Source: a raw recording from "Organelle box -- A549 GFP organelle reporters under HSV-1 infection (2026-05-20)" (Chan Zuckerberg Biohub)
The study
Live A549 human lung adenocarcinoma cells, each well carrying one of eight GFP-tagged organelle markers, are left uninfected or given mCherry-tagged herpes simplex virus 1 (HSV-1) at MOI 3 and imaged by spinning-disk confocal every 3 h.

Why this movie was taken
It is one of 16 infected fields (well B5) filmed with GFP-tagged RPL36, a marker for ribosomes; 9 uninfected fields (well A5) are the control. Fields of one well may overlap and are not independent replicates. Four panels show one field: top left, GFP-RPL36 (maximum projection, which may not span the cells' whole depth); top right, label-free phase, one plane; bottom left, the virus's mCherry, which fills infected cells, one plane; bottom right, Hoechst (DNA), one plane. There are 8 frames, at 0 to 21 h after virus was added; cells can move, divide or detach unseen between frames. Scale 0.349 µm per pixel. Fluorescence is reduced in size and shown at gamma 0.7 with fixed contrast; the brightest parts can saturate. Bleaching, drift and focus are not corrected. The field was not chosen for what it shows.

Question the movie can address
Do the ribosome marker, viral mCherry signal, nuclei and cell shape change over 21 h after virus addition, and if so, how and when?

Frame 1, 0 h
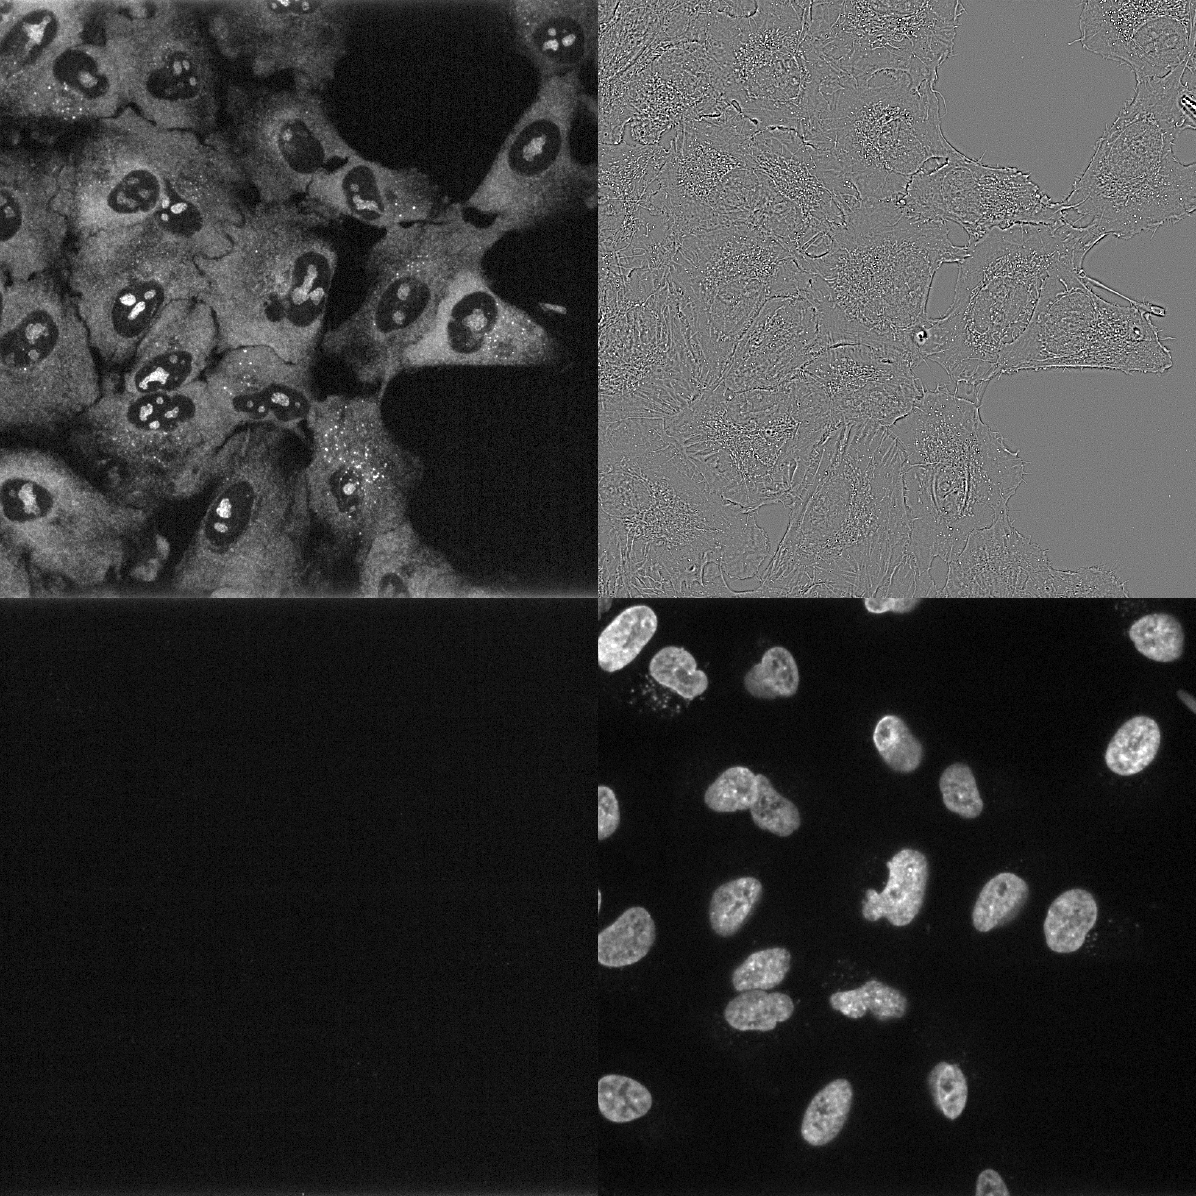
These A549 lung cells are running ordinary ribosome production, which the herpesvirus is about to exploit. RPL36 belongs to the large ribosomal subunit: it is made in the cytoplasm, imported into the nucleus, built into pre-60S particles in the nucleolus, then exported. GFP-RPL36 shows both ends of that route, with bright, irregular nucleoli where subunits are assembled, a broad cytoplasmic pool of mostly mature ribosomes, and a dark nucleoplasm that particles probably cross too sparsely to show.

HSV-1 has no ribosomes of its own. In other work, its capsids dock at nuclear pores and release DNA into the nucleus, where replication compartments grow, push chromatin aside and disturb nucleoli, while host mRNAs are degraded and viral ones translated. The movie can test whether the ribosome marker and nuclei change as viral mCherry accumulates.

At 0 h no cell shows mCherry above background, as expected before viral genes are expressed; this cannot tell us which cells have taken up virus. The cells are flat, spread and attached, with open gaps in the layer. Hoechst fills mostly oval nuclei with textured chromatin; a few are already lobed, so that shape alone will not indicate infection. Some cells hold GFP puncta, a few beside similar Hoechst specks, possibly lysosomes or autofluorescent granules rather than ribosome clusters.

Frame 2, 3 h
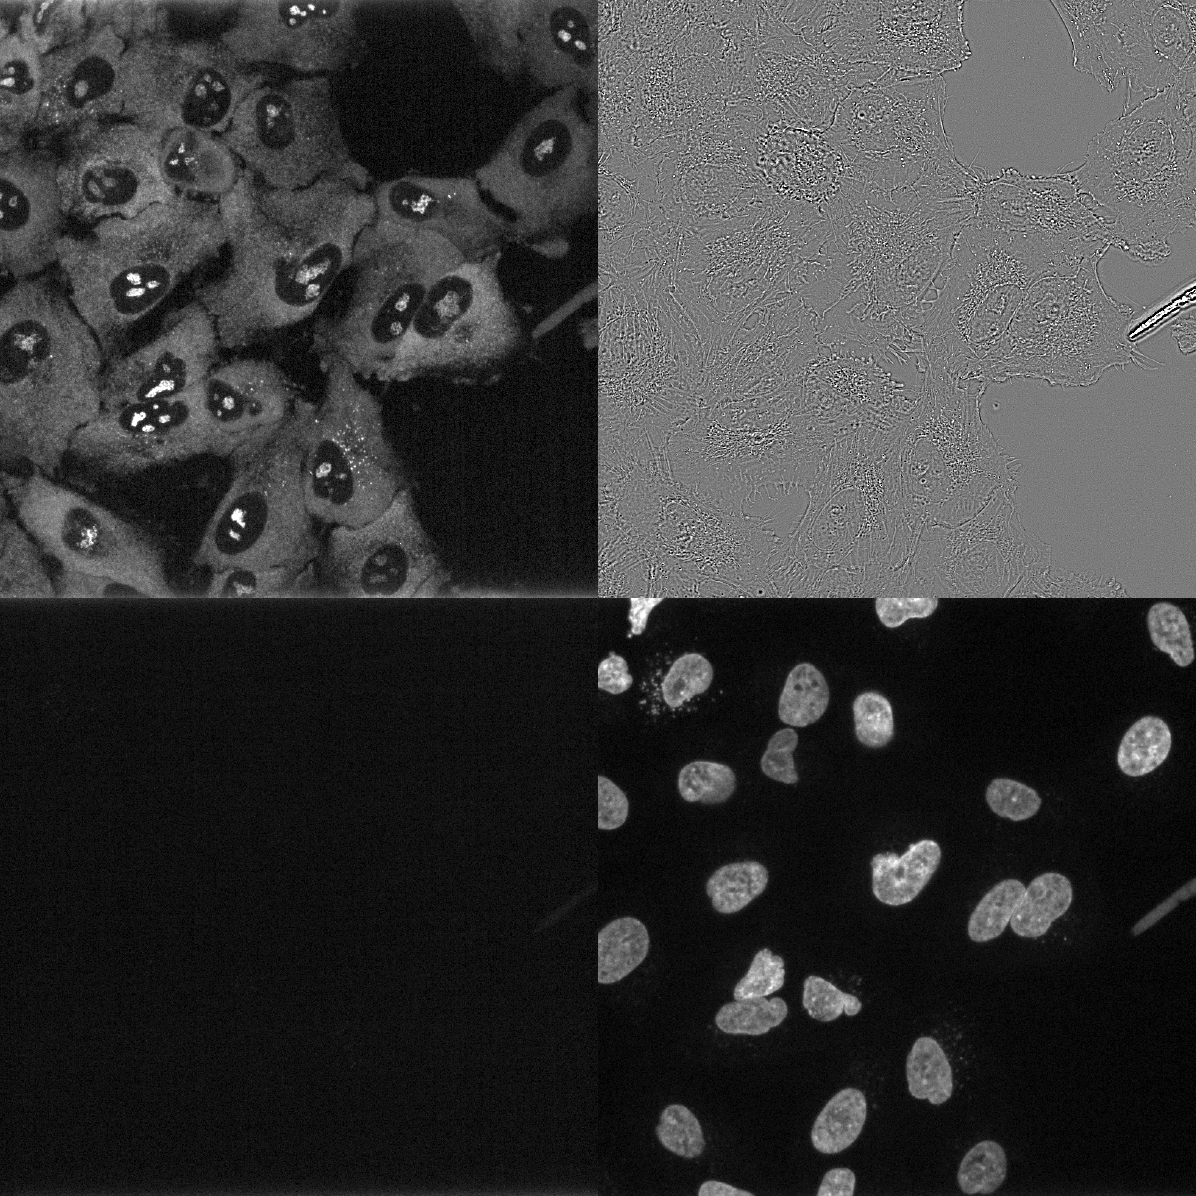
Ribosome production looks largely undisturbed three hours after virus was added: nucleoli still concentrate RPL36, the surrounding nucleoplasm is dark, and the cytoplasm keeps its broad ribosome pool. No cell shows mCherry; the faint streak in that channel is a fluorescent fibre. In other work, HSV-1 immediate-early genes are already active by this time, so virus may be in these nuclei before enough tagged protein has built up to detect. Chromatin shows no consistent clearing or pushing to the rim.

The cells remain motile: two neighbours at the gap edge now lie nucleus to nucleus, and the pointed extension of one has retracted. One upper-left cell has become compact, with a rough, high-contrast outline and a folded, dim nucleus. It may be partly detaching, squeezed or preparing to divide; infection is not established, and lifting out of the Hoechst plane could dim its nucleus.

GFP puncta are fewer in several cells. In the lower-right cell, the remaining puncta lie on the same side as Hoechst specks, modestly supporting a lysosomal or autofluorescent origin.

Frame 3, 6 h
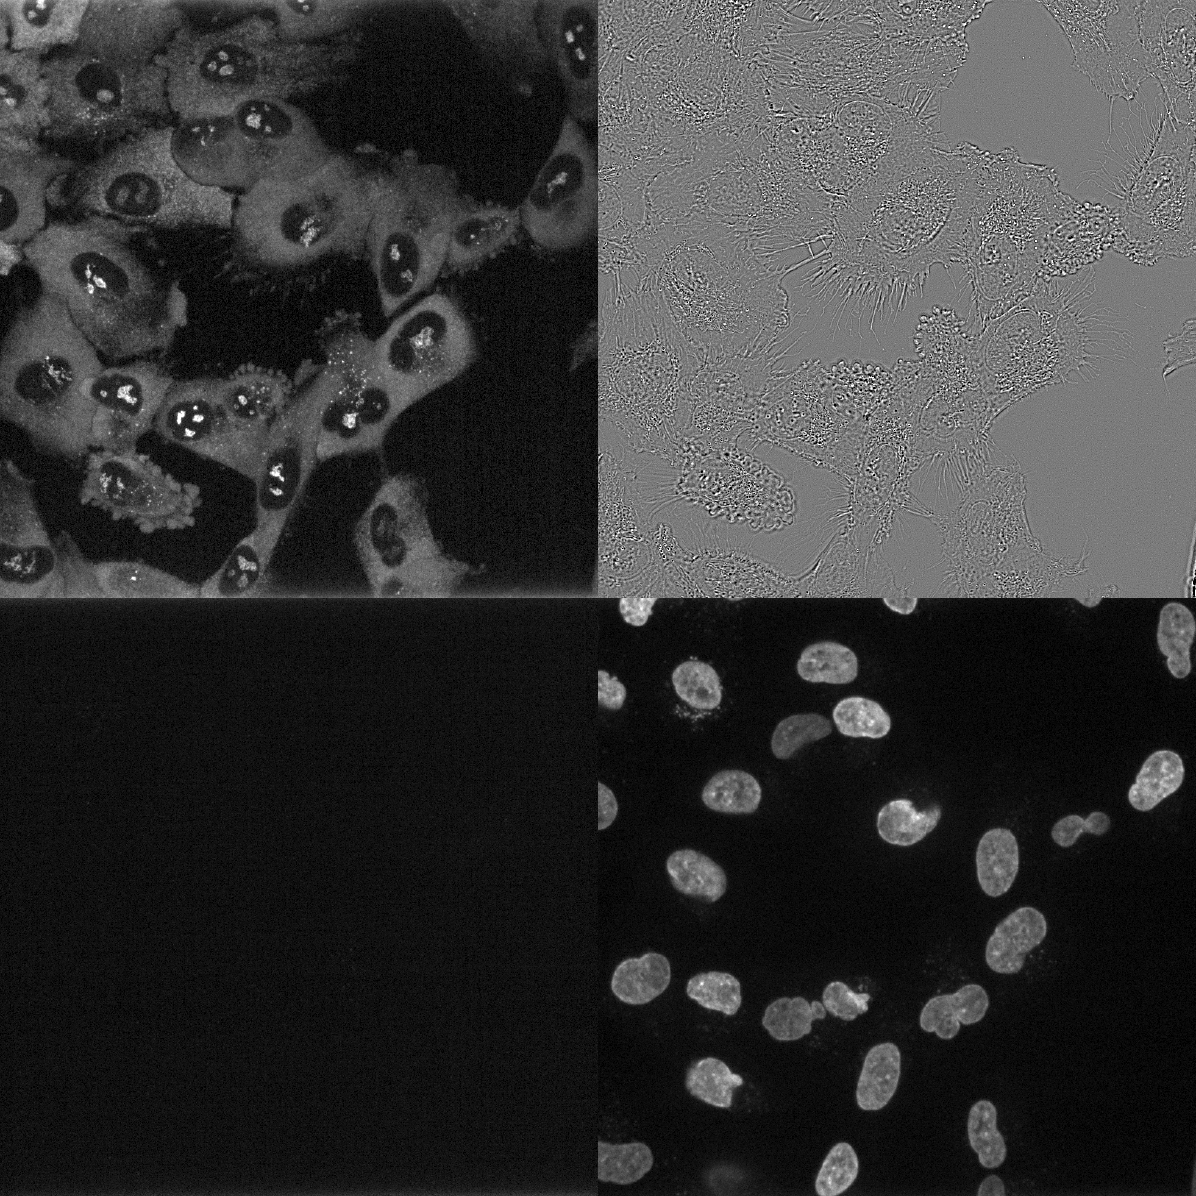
The cells are now pulling in and letting go of their neighbours, before any viral mCherry is detectable. Former contacts have opened into broad gaps, cell cover has fallen from about 70% to 57% of the field since 3 h, and the retracting edges leave thin fibres still anchored to the substrate. Several cells, most clearly one at lower left, bear rounded blebs filled with GFP-RPL36. Blebs form where cytoplasmic pressure, usually from actomyosin contraction, pushes out membrane detached from its cortex. In three uninfected fields filmed the same way, cells show no comparable blebbing at 6 h and keep or extend their cover, so imaging alone does not explain the retraction. Exposure to virus is the likely cause, though handling during inoculation, in a separate well, remains possible.

A few nuclei are indented or lobed, one a dumbbell in a contracted cell, probably because altered cytoskeletal tension deforms them; most are still rounded. Their chromatin shows no consistent clearing, and RPL36 remains concentrated in nucleoli, so cell shape changes before obvious nucleolar disruption.

The compact upper-left cell from 3 h has probably smoothed and partly respread, which argues against irreversible detachment.

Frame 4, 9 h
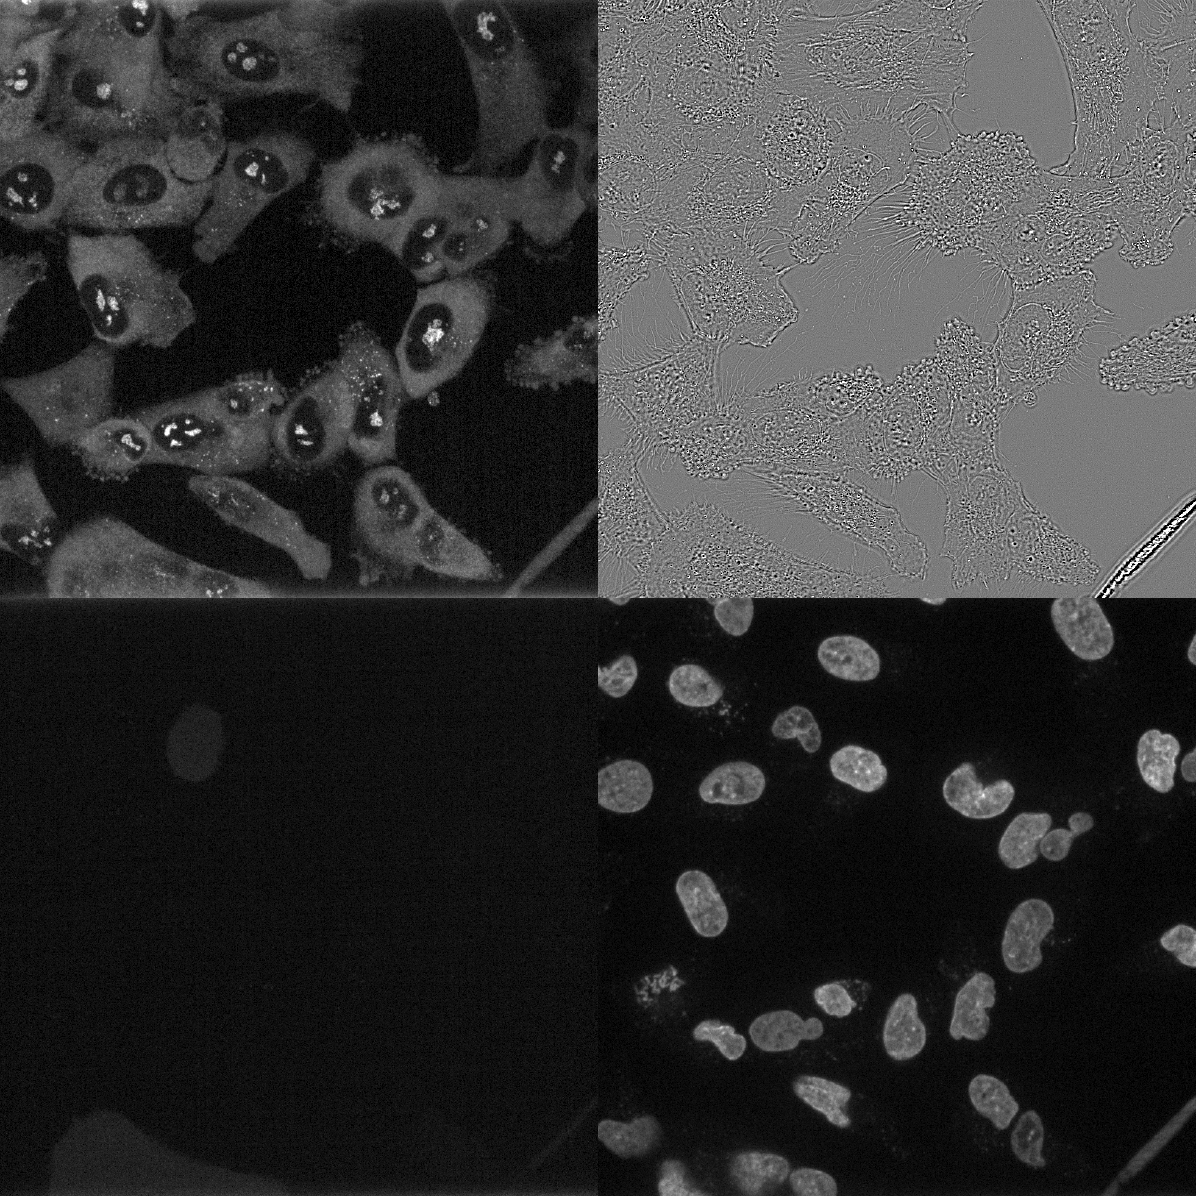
Viral gene expression has now produced detectable mCherry in two cells, the compact upper-left cell and a large, spread cell at the lower edge, with a bare trace in a third at lower right. The first two are faint and evenly filled, so the first positive cells do not share one shape. The lower-edge cell's mCherry already extends across three nuclei, so it may be multinucleate, by fusion or earlier failed division, unless cells overlap there. The rest may be uninfected or simply slower, as entry and early transcription vary between cells; in another study, onset differed by more than 3 h between cells (PMC5671993).

In neither of the two clearly positive cells does RPL36 outline a clear dark nucleoplasm with bright nucleoli, unlike most neighbours. Virus may be disturbing ribosome assembly, but cytoplasm above or below the nucleus could mask it in projection. The compact cell's nucleus is dim and deeply folded; its 6 h respreading was therefore not a lasting recovery.

A flat cell at left has lost its smooth nucleus and nucleoli, leaving clumped Hoechst bodies in evenly spread RPL36. This is probably mitotic entry, with envelope breakdown and chromosome condensation; nuclear fragmentation is possible. It shows no mCherry.

Blebbing and lobed nuclei persist in mCherry-negative cells, so neither identifies infection.

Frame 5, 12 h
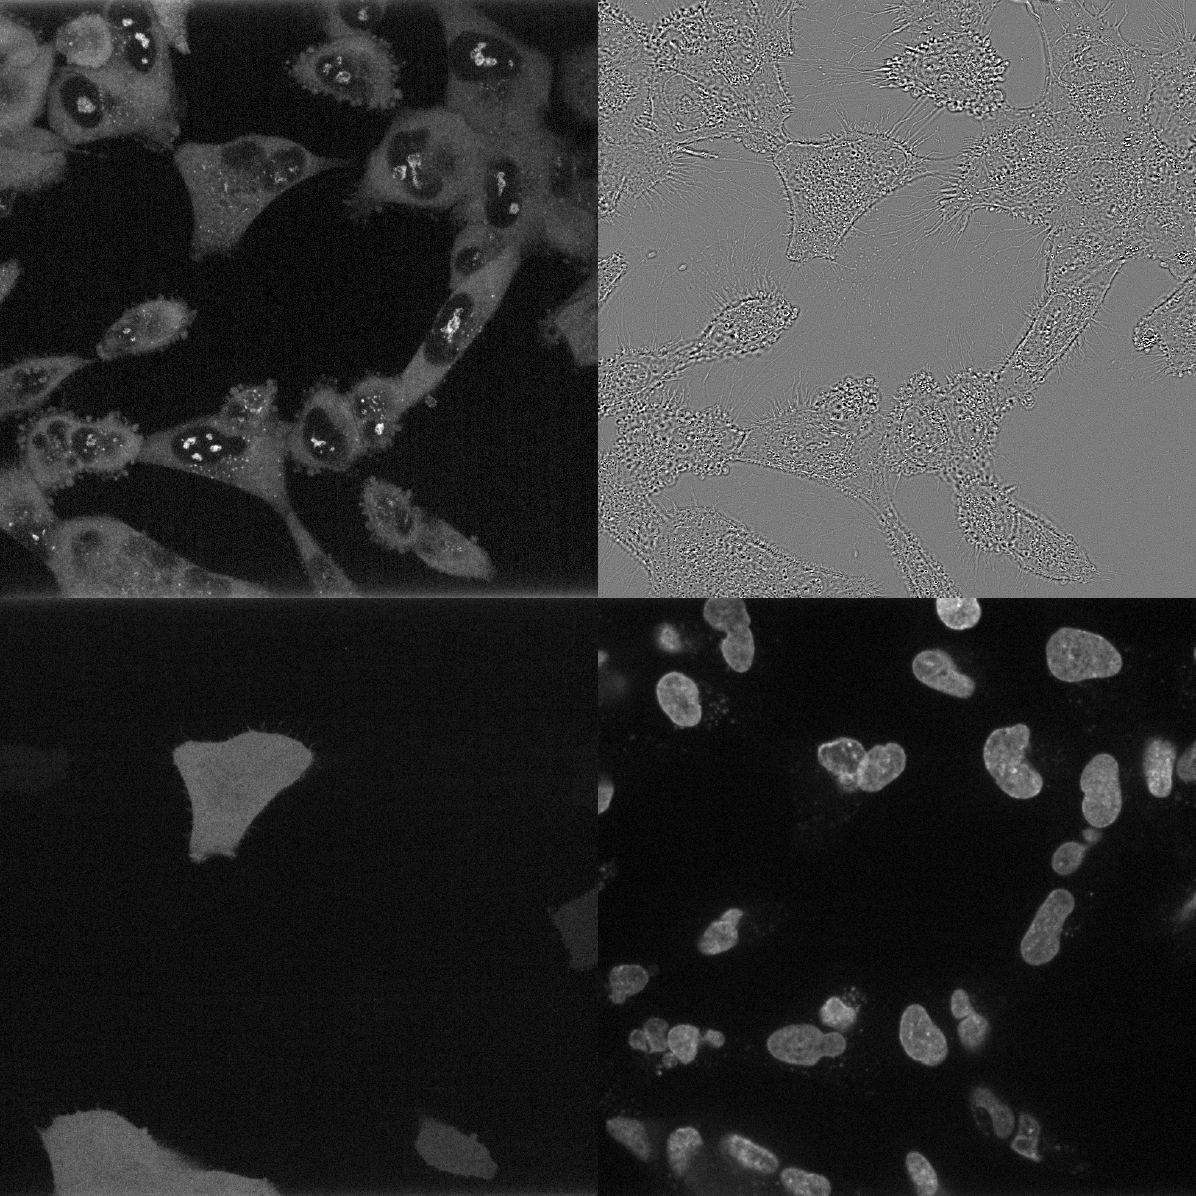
Viral protein is accumulating quickly in the first cells, and their nuclei now look altered. The lower-edge cell is clearly brighter in mCherry, the lower-right cell has risen from a trace to clear signal, and fainter signal appears at the right and far-left edges.

A strongly positive, spread cell now occupies the place of the compact cell and its negative neighbour. It holds two nuclei in evenly mCherry-filled cytoplasm, and the two are at different stages: one has a pale interior, Hoechst at the rim and no bright nucleoli, while the other keeps textured chromatin and RPL36 foci. That fits an infected cell having just fused with its neighbour through viral glycoproteins; unseen movement of a binucleate cell is also possible. The lower-right cell's nucleus also has a pale interior with Hoechst at the rim, as expected if replication compartments displace chromatin.

In the lower-edge cell RPL36 outlines dark nuclei without bright nucleoli. With the binucleate cell's first nucleus, this strengthens the case for disturbed ribosome assembly, while many negative cells keep bright nucleoli.

Contraction and blebbing are strongest in mCherry-negative cells. One near the left edge contains several nuclear bodies, perhaps from faulty division; its link to the 9 h mitotic candidate is uncertain.

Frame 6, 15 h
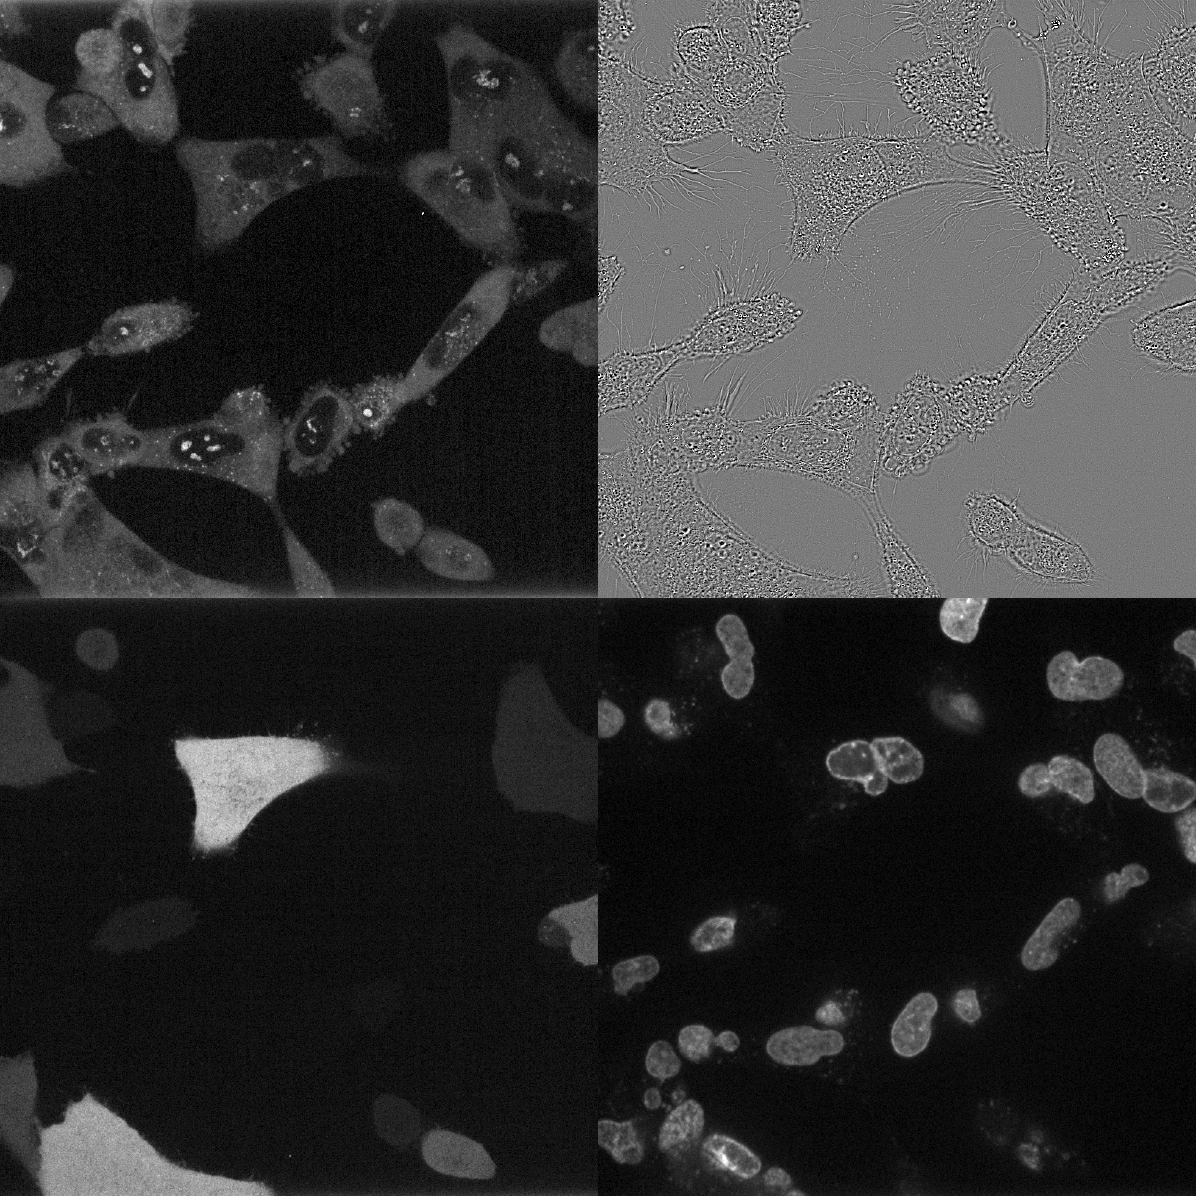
Infection is advancing at different speeds in different cells. The two large positive cells are now far brighter in mCherry, and weak signal has appeared in several more, including a small rounded cell at upper left, a spread cell at upper right and the elongated cell at left. That left cell and the neighbour of the lower-right positive cell were blebbing while mCherry-negative at 12 h, so blebbing may sometimes precede detectable viral protein, although other blebbing cells remain negative.

In the binucleate cell, both nuclei now have pale interiors with Hoechst at the rim; only one did at 12 h. The second nucleus also holds fewer RPL36 foci. Replication compartments probably expanded there after the cytoplasm was shared, but this does not show whether fusion delivered the virus.

The upper-right positive cell contains two nuclei and ends sharply against a neighbour still at background. One of its nuclei, and that of the newly positive left cell, still has RPL36-rich nucleoli, suggesting that nucleolar disruption comes after early mCherry accumulation. The lower-right pair has become smoother and largely filled with RPL36, with dim Hoechst: probably rounding that lifts the nuclei out of plane, though chromatin loss cannot be excluded.

